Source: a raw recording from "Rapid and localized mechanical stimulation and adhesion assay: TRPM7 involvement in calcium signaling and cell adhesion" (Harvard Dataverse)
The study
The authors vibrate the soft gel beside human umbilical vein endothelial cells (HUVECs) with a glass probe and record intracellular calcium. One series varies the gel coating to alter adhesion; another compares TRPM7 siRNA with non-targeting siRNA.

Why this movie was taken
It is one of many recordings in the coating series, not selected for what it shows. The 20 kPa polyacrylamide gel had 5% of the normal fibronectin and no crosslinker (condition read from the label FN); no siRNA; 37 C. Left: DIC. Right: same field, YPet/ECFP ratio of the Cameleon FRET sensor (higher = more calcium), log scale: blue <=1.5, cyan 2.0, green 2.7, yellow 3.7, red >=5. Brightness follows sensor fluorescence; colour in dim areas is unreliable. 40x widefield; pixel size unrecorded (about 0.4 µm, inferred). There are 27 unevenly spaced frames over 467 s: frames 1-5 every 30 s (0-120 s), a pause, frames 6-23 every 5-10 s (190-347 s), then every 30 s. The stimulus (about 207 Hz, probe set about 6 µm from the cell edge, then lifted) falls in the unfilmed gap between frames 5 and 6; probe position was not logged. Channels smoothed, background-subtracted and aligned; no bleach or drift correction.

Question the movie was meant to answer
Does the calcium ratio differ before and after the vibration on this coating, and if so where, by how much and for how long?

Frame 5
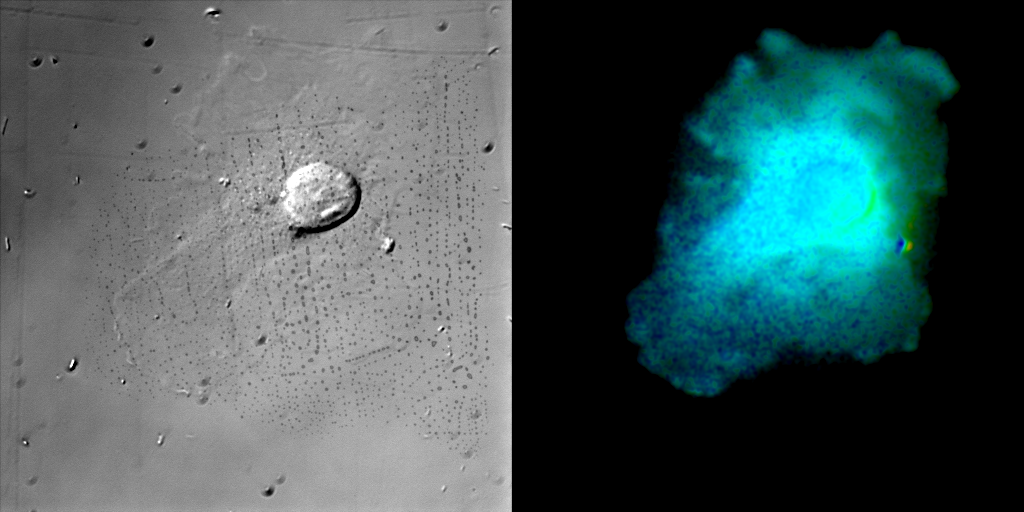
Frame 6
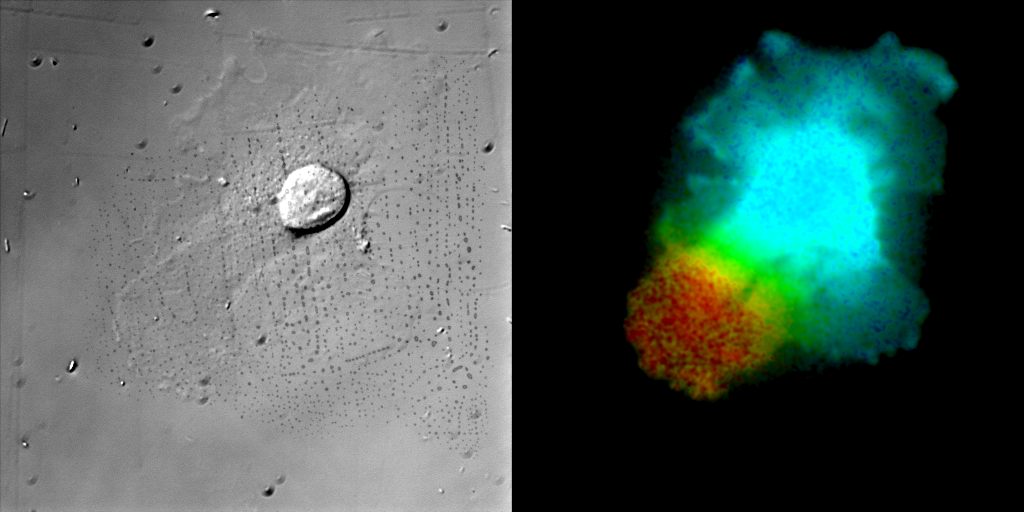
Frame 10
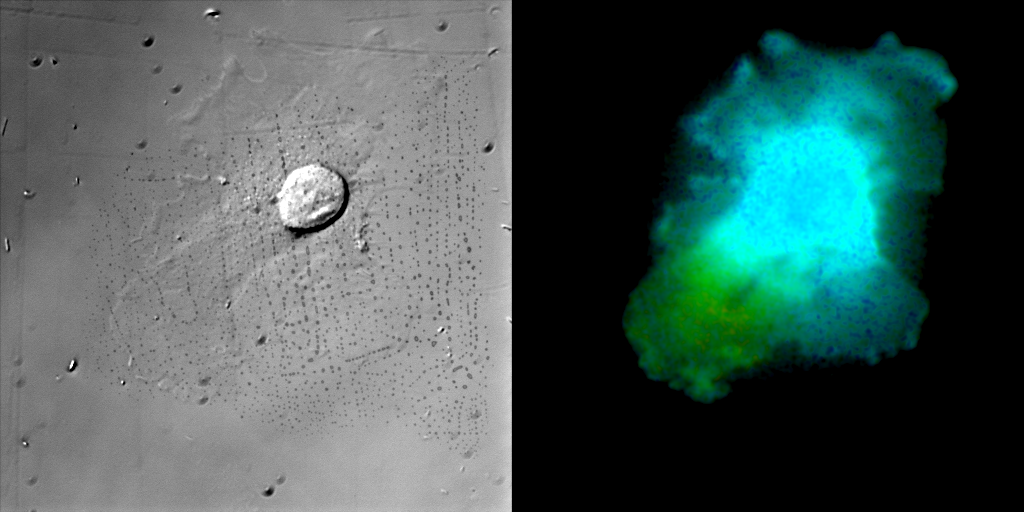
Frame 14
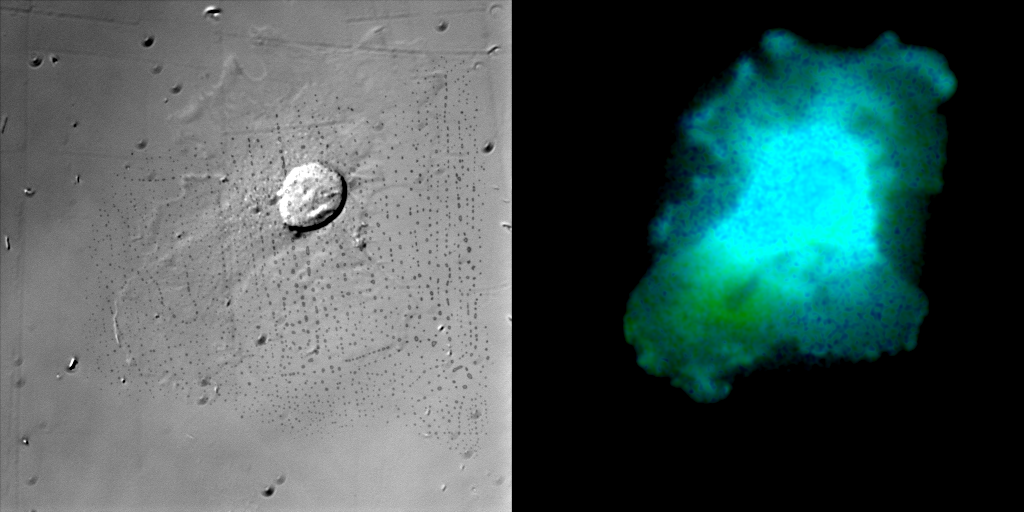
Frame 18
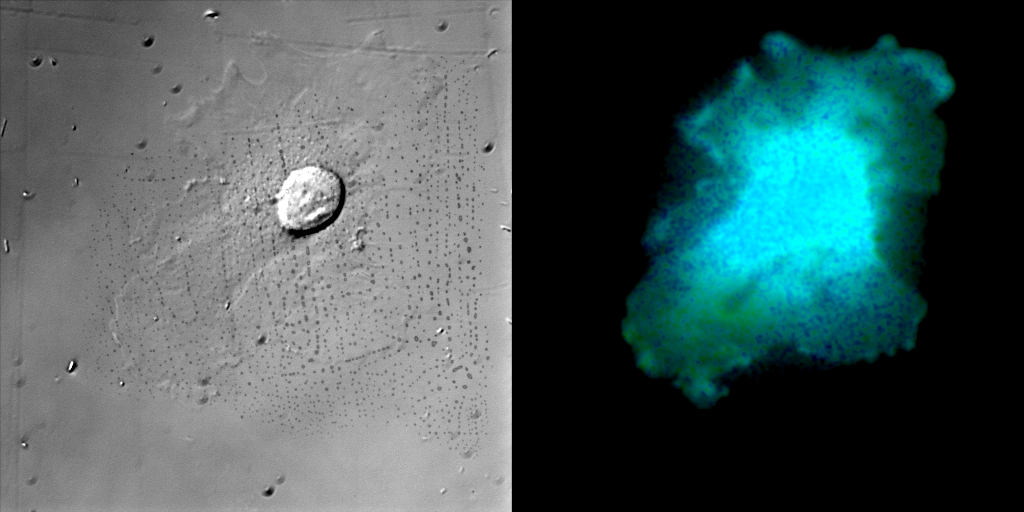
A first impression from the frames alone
A dark slit at the lobe's neck becomes distinct across the stimulus gap, and the last calcium lingers around it. Seen: a short, oblique, sensor-poor slit is visible at the lobe-body junction in the first frame after vibration. It stays in nearly the same place to the end and is not distinct in frames 1-5. The slow-clearing patch (about 2.5, then 2.2-2.35) lies around and just below it and shrinks toward it, with a trace still there in frame 21. The notes describe the patch but not the slit. Inference: the slit could be a fold, an indentation, locally thinned cytoplasm or a displaced organelle left by the mechanical event. The slow tail could then be residual entry or release at a damaged or strained site rather than slow pumping in thick cytoplasm. Dim-pixel bias alone is unlikely, because the slit persists after the excess has gone.

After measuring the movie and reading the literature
Old dark mark; slow calcium patch beside it
In this one cell the dark slit was already there, just as dark, before the gel was shaken, so shaking did not make it; a small patch beside it really does stay high in calcium longer than equally bright parts of the same lobe, for a reason this movie cannot show.

First, what cannot be tested: the cause of the slow calcium. There is no membrane, store or damage marker, no probe position and no raw channels.

After the gel is vibrated, calcium rises throughout one lobe of this endothelial cell and clears over about two and a half minutes. The first reader saw a dark slit at the lobe's neck become distinct across the unfilmed stimulus, and proposed that the last calcium lingered around mechanical damage there.

The slit is real but is not an event. With brightness separated from ratio colour, the same mark is present in 5 of 5 frames before stimulation. Its brightness relative to its surroundings is 0.8265 +/- 0.0046 beforehand and changes by 0.0003 across the gap. A search for newly darkened marks misses it, yet finds it when it is digitally erased from frames 1-5. It lies along a ridge and particle already visible in DIC. This meets the reader's own refutation test. It deepens slightly over later minutes, which is uninterpreted.

The lingering calcium is real in this one cell. A patch near (224,319) starts no higher than equally bright lobe pixels (0.82 versus 0.85 in log ratio) but is 0.32 versus 0.17 in frame 16 and 0.09 versus 0.01 in frame 21. Odd and even frames agree on its place within about 7 px, and none of 51 other lobe regions equals it. Brightness and early amplitude do not account for it. It sits about 24 px from the slit's middle and 9 px from its nearest edge. The slit itself is lower, though it too clears more slowly than matched pixels (97 versus 67 s to a quarter, patch 107 s), so the slow zone does include it.

Some results went against a clean focus: the maximum is elsewhere in frame 18, a simple diffusion model fits badly, and a focus wobble in frames 14-15 makes the brief plateau untrustworthy. The patch survives removing frames 13-16. Widefield depth mixing and uneven background remain possible contributors.

Of five other movies, three responded clearly. All three end with a focal residue, but near the margin and early peak; an interior one occurs in none. New dark marks near the late focus: none of four responders.

Damage marked by the slit is not supported. The nearest opened paper, from the same group, separates local from global responses; the source averages one region near the probe; wound studies show residues at known holes. What is left is small: one cell's uneven calcium recovery, beside a mark that was already there.

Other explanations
1. Damage or strain that made the slit: below 0.05; the mark predates the stimulus. Damage or prolonged entry at the patch with no visible mark: about 0.12. Against: frame 6 is lobe-wide and the patch is not its maximum (excess -0.04). Not excluded: up to 70 s are unfilmed, and the slit region is itself among the slower-clearing areas.
2. Thickness or dim-pixel bias: about 0.1. Against: at baseline brightness 100-120, dlnR is 0.251 near the patch and 0.139 elsewhere; after regression on brightness and early amplitude the patch is still within 0.002-0.016 of the largest residual (about 3 SD). For: brightness is only a proxy for thickness, and R2 falls to 0.35.
3. Diffusion plus thickness-dependent clearance: the fitted late maximum moves x=178-206 and never reaches the patch, but the model under-predicts the whole tail, so this is weak evidence.
4. Focus or motion: DIC particle and body shift about 3 px in frames 14-15, so the plateau at frames 12-16 is not evidence of renewed entry. The patch remains with frames 13-16 removed.
5. Pre-existing topography (a particle under the cell) favouring local entry or slow clearance: about 0.12; only proximity in one cell.

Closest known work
Nearest opened: PMC3203865 (opened, selected passages), same group, HUVECs on vibrated gels with the same Cameleon; separates local from global responses by cell thirds and finds mainly local ones when the ER pump or PLC is blocked. In the passages read it does not describe a late interior focus. What is left as new is only that: one interior slow patch in one cell.
PMC4422584 (opened, selected passages): the source; local transient near the probe; no regional recovery or slit found.
PMC7895973 (opened, selected passages): laser wounds in MCF7; calcium accumulates near the wound and decays after closure at about 5-7 s. Similar local residue; here no wound is shown and the tail is far longer.
PMC11213468 (abstract only): localised TRPV4 calcium entry at endothelial microdomains under flow; different stimulus.
PMC10161044 (abstract only): endothelial membrane repair; bears on the damage rival only.

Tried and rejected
Image shift as the cause of slit 'appearance': the slit moves only about 1-1.5 px. Dark spot at (262,340) as a drift control: fixed to 0.06 px even during the wobble, so probably optical dust and unable to prove stage stability (inference). Saturation: slit brightness 125-148, below 255. Diffusion-clearance model: poor fit, not relied on. Plateau at frames 12-16 as a second calcium event: not separable from focus wobble.
Processing: the movie is a ratio rendering after smoothing (sigma 1.5 px), per-frame background subtraction and channel alignment. These could bias ratios in dim areas, but a fixed offset would not produce a patch that differs from equally bright pixels and returns to baseline; an uneven background or a local misalignment cannot be fully excluded without raw channels. Widefield projection could mix signal from different depths at the lobe/body junction, so part of the patch's slowness could be out-of-focus signal. Brightness is not a pure thickness measure: it rose from 77 to 104 in the lobe with the ratio, so the slow deepening of the slit is not interpreted. The absolute slit contrast is modest against all in-cell brightness structure (z=-1.4, which includes cell edges); its stability, not its depth, is the evidence.

